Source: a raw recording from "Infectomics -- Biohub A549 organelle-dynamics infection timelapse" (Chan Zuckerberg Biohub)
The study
Live A549 human lung adenocarcinoma cells carrying a fluorescent organelle reporter are filmed on Mantis, a combined label-free and light-sheet microscope, with or without virus. With this marker the archive has uninfected control wells and wells given dengue virus at MOI 5, eight fields each.

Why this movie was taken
It is one field of an uninfected control (well B1; no virus or vehicle added), for comparison with the dengue wells. Nobody chose it for an event, and it may be uneventful. Top: light-sheet fluorescence, green = G3BP1, a cytosolic protein that gathers in stress granules. Magenta is the viral sensor channel, but this well shows only background there, so its cells appear to lack the sensor. Bottom: label-free phase of the same field, one plane. 125 frames, 10 min apart, from 4.5 to 25.17 h after the other wells were infected; 0.177 µm per pixel. The fluorescence is a projection that may not span the whole cell depth, shown with gamma 0.7 and fixed contrast; the brightest parts can saturate. Bleaching, drift and focus are uncorrected. Fields of one well can overlap.

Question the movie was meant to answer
Without virus, how do the distribution and brightness of G3BP1, and the shape, movement and fate of the cells, behave over about 20 h?

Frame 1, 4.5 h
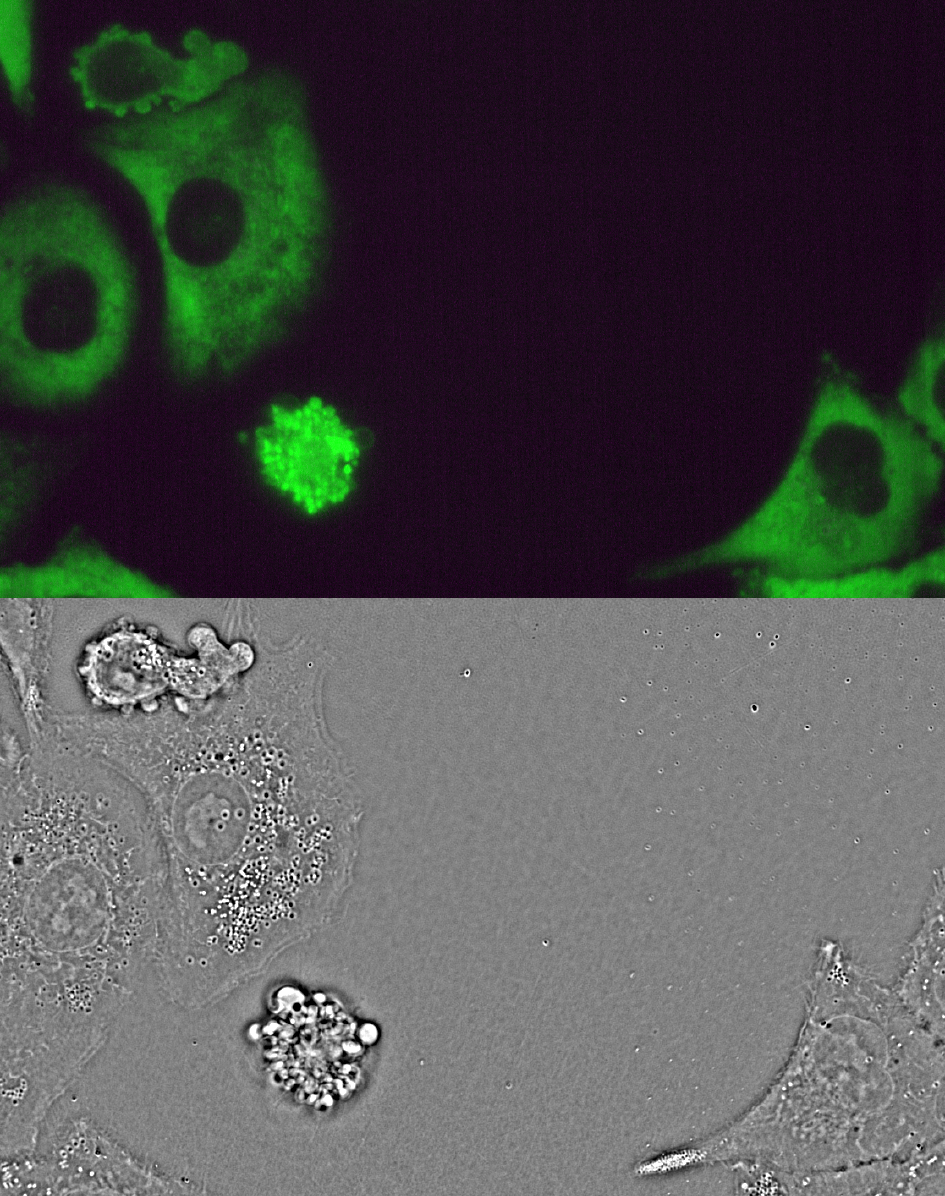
These A549 lung adenocarcinoma cells carry labelled G3BP1, an RNA-binding protein that is normally dispersed in the cytosol. When stress stalls translation, G3BP1 binds the mRNA released from polysomes and condenses with it into stress granules. Viruses can trigger or suppress that response, so this uninfected well asks what G3BP1 and the cells do on their own over about 20 h.

At the start the spread cells appear unstressed by this measure: G3BP1 fills their cytoplasm almost evenly, is largely excluded from the nuclei, and forms no obvious granules. Phase shows intact nuclei with nucleoli, and the two large neighbours hold many perinuclear vesicles or droplets, perhaps lipid droplets or lysosome-related bodies. They spread thin lamellae onto open substrate, while the cell across the gap is drawn into a tapering process, which suggests polarity, though one frame cannot show its direction of travel.

Two cells are not healthy, even without virus. One is rounded into a cluster of blebs, probably late in apoptosis. Its bright lumps of G3BP1 match the blebs in phase, so they more likely reflect cytoplasm packed into a shrunken cell than stress granules; a few swollen blebs hold little G3BP1. The other, above the large cell, is contracted and blebbing but still excludes G3BP1 from its nuclear region, so it may be dying at an earlier stage or detaching.

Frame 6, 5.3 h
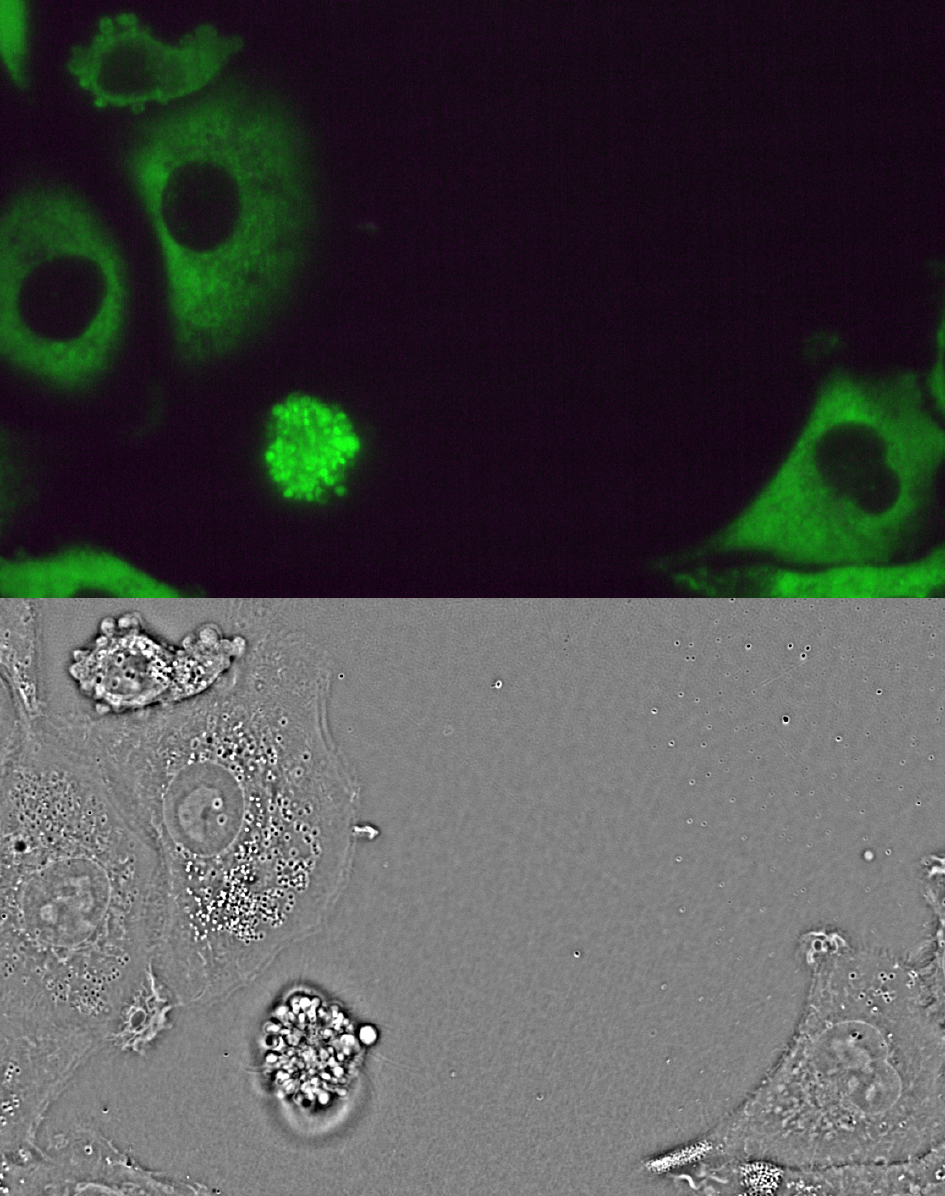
The spread cells keep G3BP1 dispersed and stay free of granules over these 50 minutes, so they still show no stress response. Their slight dimming, clearest toward the large cell's margin, comes without loss of its thin lamella in phase, so bleaching or a focal shift explains it better than G3BP1 loss.

The contracted cell beside the large cell still has a working cortex: its big end blebs shrink and new ones form between frames, as expected when actomyosin pressure tears membrane from the cortex and actin then rebuilds beneath it. That fits early death or failed spreading. The rounded cell stays a packed, G3BP1-bright cluster, but it is not inert: by 5.2-5.3 h phase shows a broad, out-of-focus bulge swelling along its lower side, outside the layer that the light sheet captures. That makes late apoptosis only one possibility.

The tapered cell across the gap, already folded at its upper tip at 4.5 h, keeps ruffling there, opposite the anchored process, which is therefore probably its tail, though its body barely advances. The large neighbour on the left also raises a ruffled patch at its lower edge by 5.3 h. A small fragment with faint G3BP1 reaches the large cell's edge, perhaps shed by another cell.

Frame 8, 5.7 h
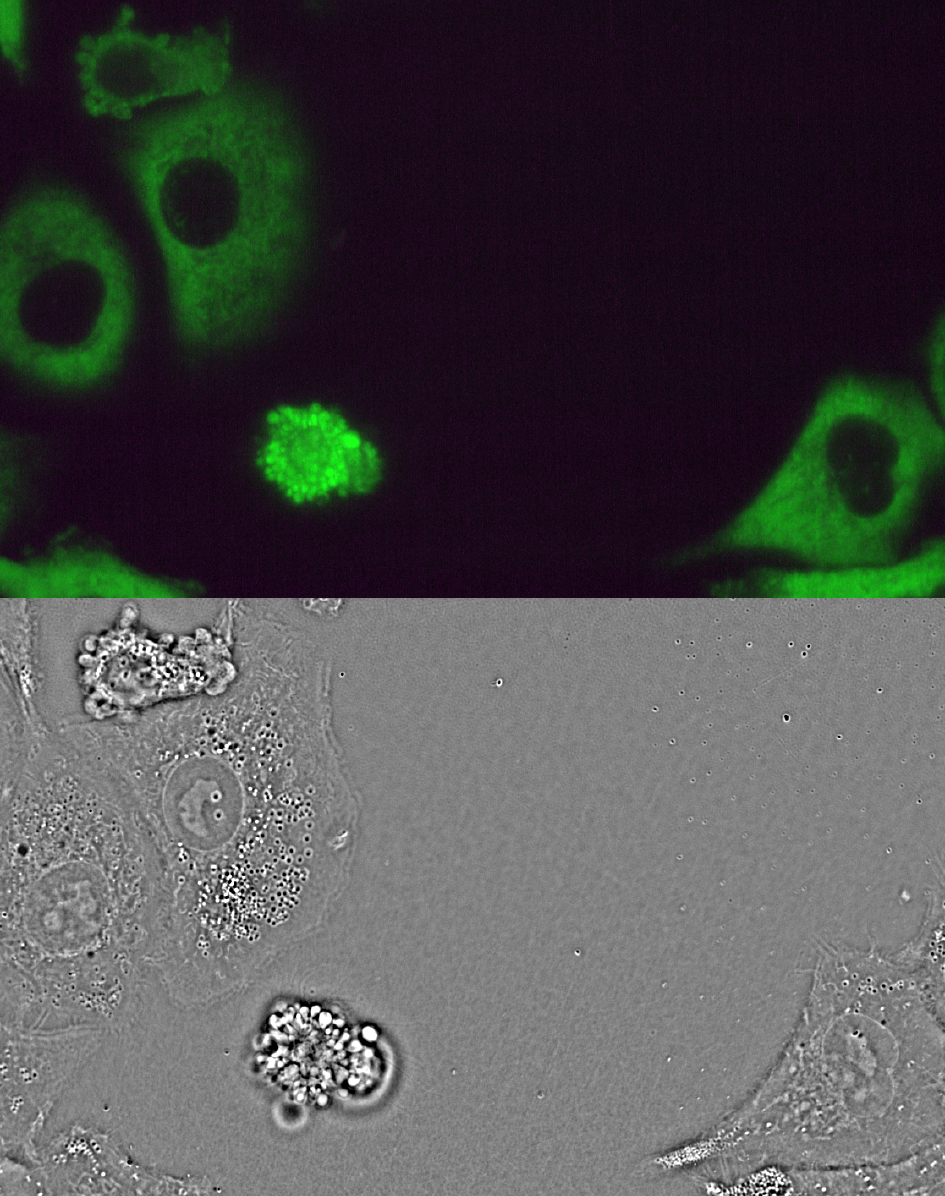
The rounded cell is more active than a late apoptotic remnant should be. The bulge that lay along its lower side at 5.3 h stands at its lower flank by 5.5 h, now with G3BP1 in it, and on its side by 5.7 h, about a quarter turn in 20 minutes. A swollen bleb on the same flank stays where it was while the bulge moves past, so the bulge has travelled round the body rather than being carried by a rolling cell. This suggests that membrane detaches from the cortex ahead of the bulge and is pulled back behind it, under contractile pressure. The G3BP1 in the bulge is more dilute than in the packed body, so cytoplasm has flowed into it. My late-apoptosis reading is therefore less secure: this may be a live, poorly attached cell or one dying earlier than I thought. The contracted cell keeps remodelling its blebs.

Among the spread cells, the tapered cell loses its tip ruffle by 5.5 h, so it had not established a lasting front. The lower-left cell instead raises fine, G3BP1-containing protrusions along its free edge. The fragment is now inside the large cell's margin, probably bound to its surface and carried inward by retrograde actin flow. G3BP1 remains dispersed in these cells, with no stress granules.

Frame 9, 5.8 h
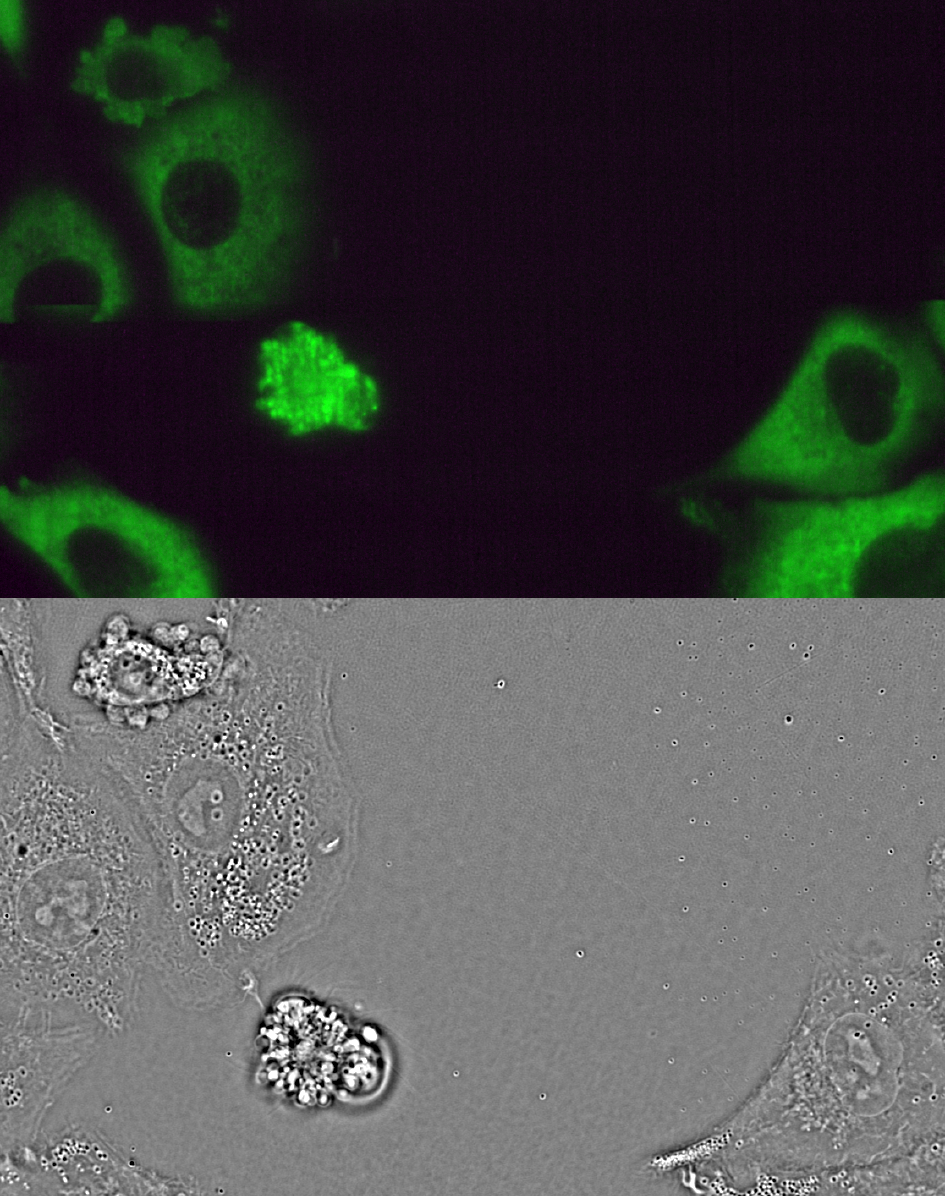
The spread cells remain unstressed: G3BP1 is still dispersed and excluded from their nuclei. The fluorescence below the large cell is displaced upward by an acquisition fault, so the cut nucleus and apparent jump are not cell movement; phase shows these cells in place with intact nuclei. The displacement brings more of the two bottom cells into view, and they too lack stress granules.

The rounded cell keeps its large bulge on the same side, although a small bleb beneath it has gone. Ordinary blebs expand for about 10-30 s, then retract over 1-2 minutes as a new cortex contracts (PMC4632591), so this bulge is either stabilised by a cortex of its own or repeatedly renewed; frames 10 minutes apart cannot distinguish these. Its streaked G3BP1 texture is probably distortion rather than new granules. A thin strand now links it toward the large cell's lower margin, perhaps a filopodium, retraction fibre or debris.

The contracted cell replaces its blebs again, and the bottom-right cell raises small G3BP1-containing protrusions beside the tapered cell's tail. The fragment moves slightly farther inward, supporting retrograde transport.

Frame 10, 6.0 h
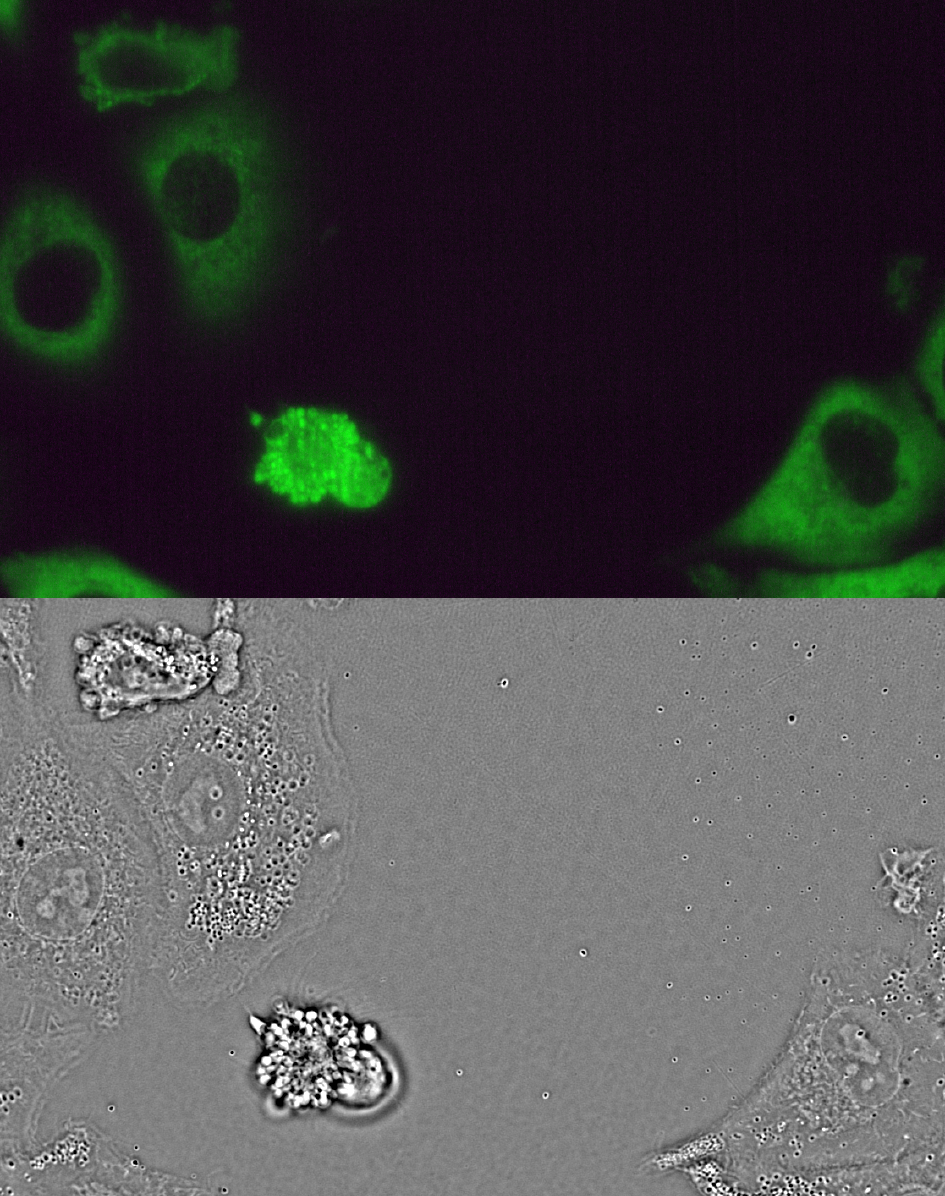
The rounded cell's large bulge is still in place and now filled with almost uniform G3BP1, nearly as bright as the packed body, whereas at 5.7 h it was more dilute. Cytosol has probably kept flowing or mixing into it, so its membrane still holds soluble protein. That argues against a ruptured remnant but does not show the cell will survive, and focus or saturation could exaggerate the match.

The strand that reached toward the large cell is gone, leaving a short spike with a G3BP1-containing knob on the rounded cell. This favours a cytoplasmic tether that let go and recoiled over debris.

The contracted cell loses most of its lower blebs and swells at the end touching the large cell, so its pressure release has shifted there. Above the tapered cell, a ruffled patch with faint G3BP1 enters the field, either a neighbour's protrusion or a loose fragment.

With registration restored, the spread cells show whole nuclei and no granules; the large cell's dimmer periphery again lacks any matching loss in phase.

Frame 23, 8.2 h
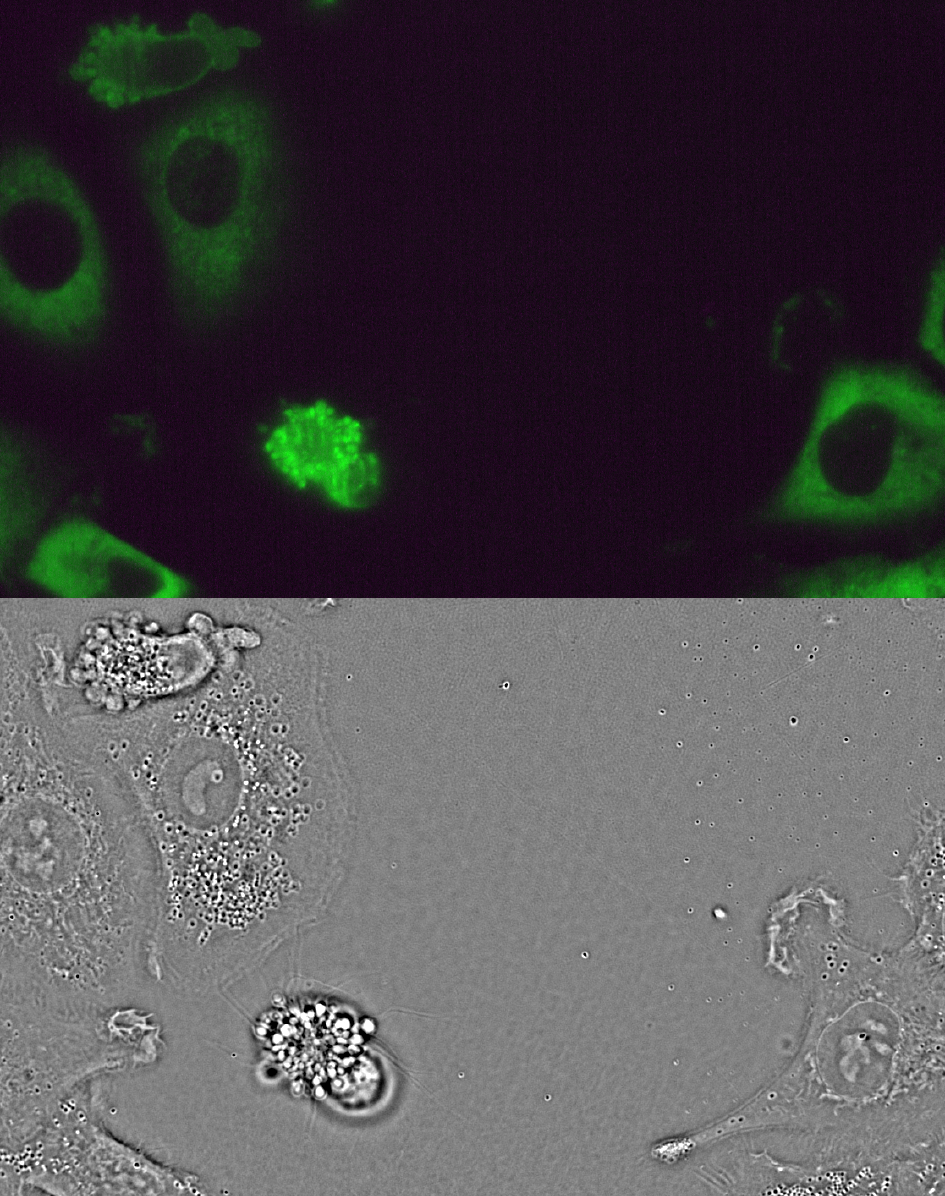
The tapered cell is now probably polarising. From about 7.5 h its upper tip sends out a narrow protrusion, which by 8.2 h carries a broad, curved ruffling front with faint G3BP1. Its opposite process thins as cytoplasm leaves it but stays anchored by a knob, strengthening the tail reading. The nucleus barely advances, so protrusion still leads net migration. The lower-left group also extends a ruffled lamella toward the rounded cell, while one of its cells thickens and pulls back its edge at 7.3-7.8 h, leaving retraction fibres.

The rounded cell keeps its bulge for these two hours. Its G3BP1-filled area shrinks at 7.2-7.5 h and returns by 7.8 h with a bright rim and dimmer interior, but phase shows the bulge standing throughout and the cell's outline hardly changing in area. The light sheet has therefore probably cut it at different heights, rather than the bulge emptying and refilling. So long-lived a bulge probably has its own cortex. Fine fibres around the cell suggest it retains substrate attachments.

The large cell's peripheral G3BP1 signal returns at 6.3-6.7 h and fades again, so focus explains its fast swings; bleaching may still contribute to the slower decline beneath them. The contracted cell still remodels its blebs, and the spread cells show no stress granules.

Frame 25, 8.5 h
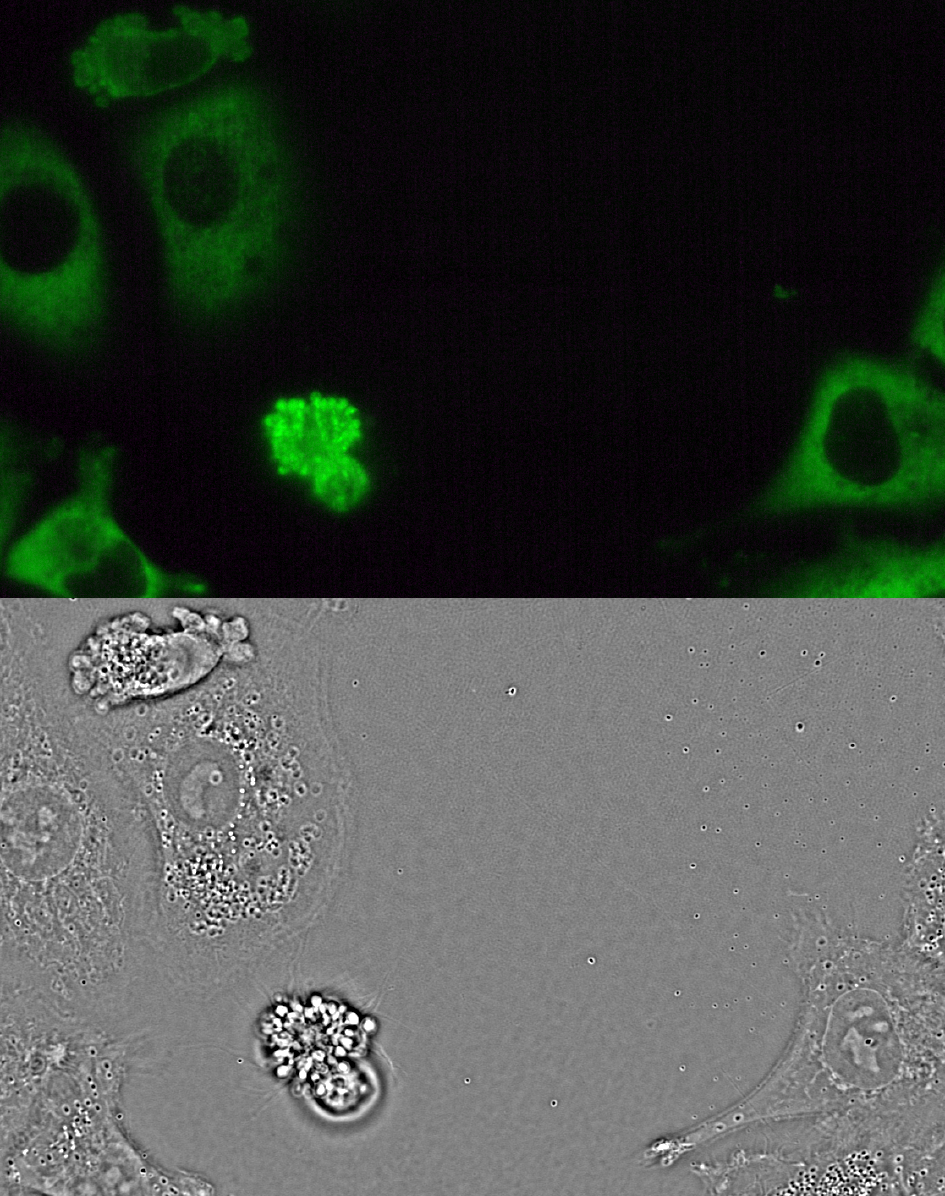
The migrating fronts are unstable. The tapered cell's broad ruffle shrinks by 8.3 h and is gone by 8.5 h, leaving a thinner, flatter lamella with a small G3BP1-containing tip. Its ruffles probably folded back or flattened as actin protrusion lost out to retraction, or never gained enough adhesion. Polarity may still persist, because the nucleus shifts slightly toward that side while the tail stays anchored. My polarising reading is therefore tentative.

The lower-left group's ruffle also flattens into a spread lamella edged with fine spikes. A G3BP1-filled arm appears behind it by 8.5 h, suggesting cytoplasm is following the protrusion. Focus may exaggerate this, since the large cell's periphery brightens at the same time.

The rounded cell's bulge, now at its lower flank, is a rimmed sphere with dark cavities at 8.3 h and looks fuller at 8.5 h. Its phase outline is unchanged, so the difference is probably the depth of the section; the cavities are probably vacuoles or organelles that exclude G3BP1. The contracted cell replaces its elongated end bleb with smaller ones. Spread cells remain free of stress granules.

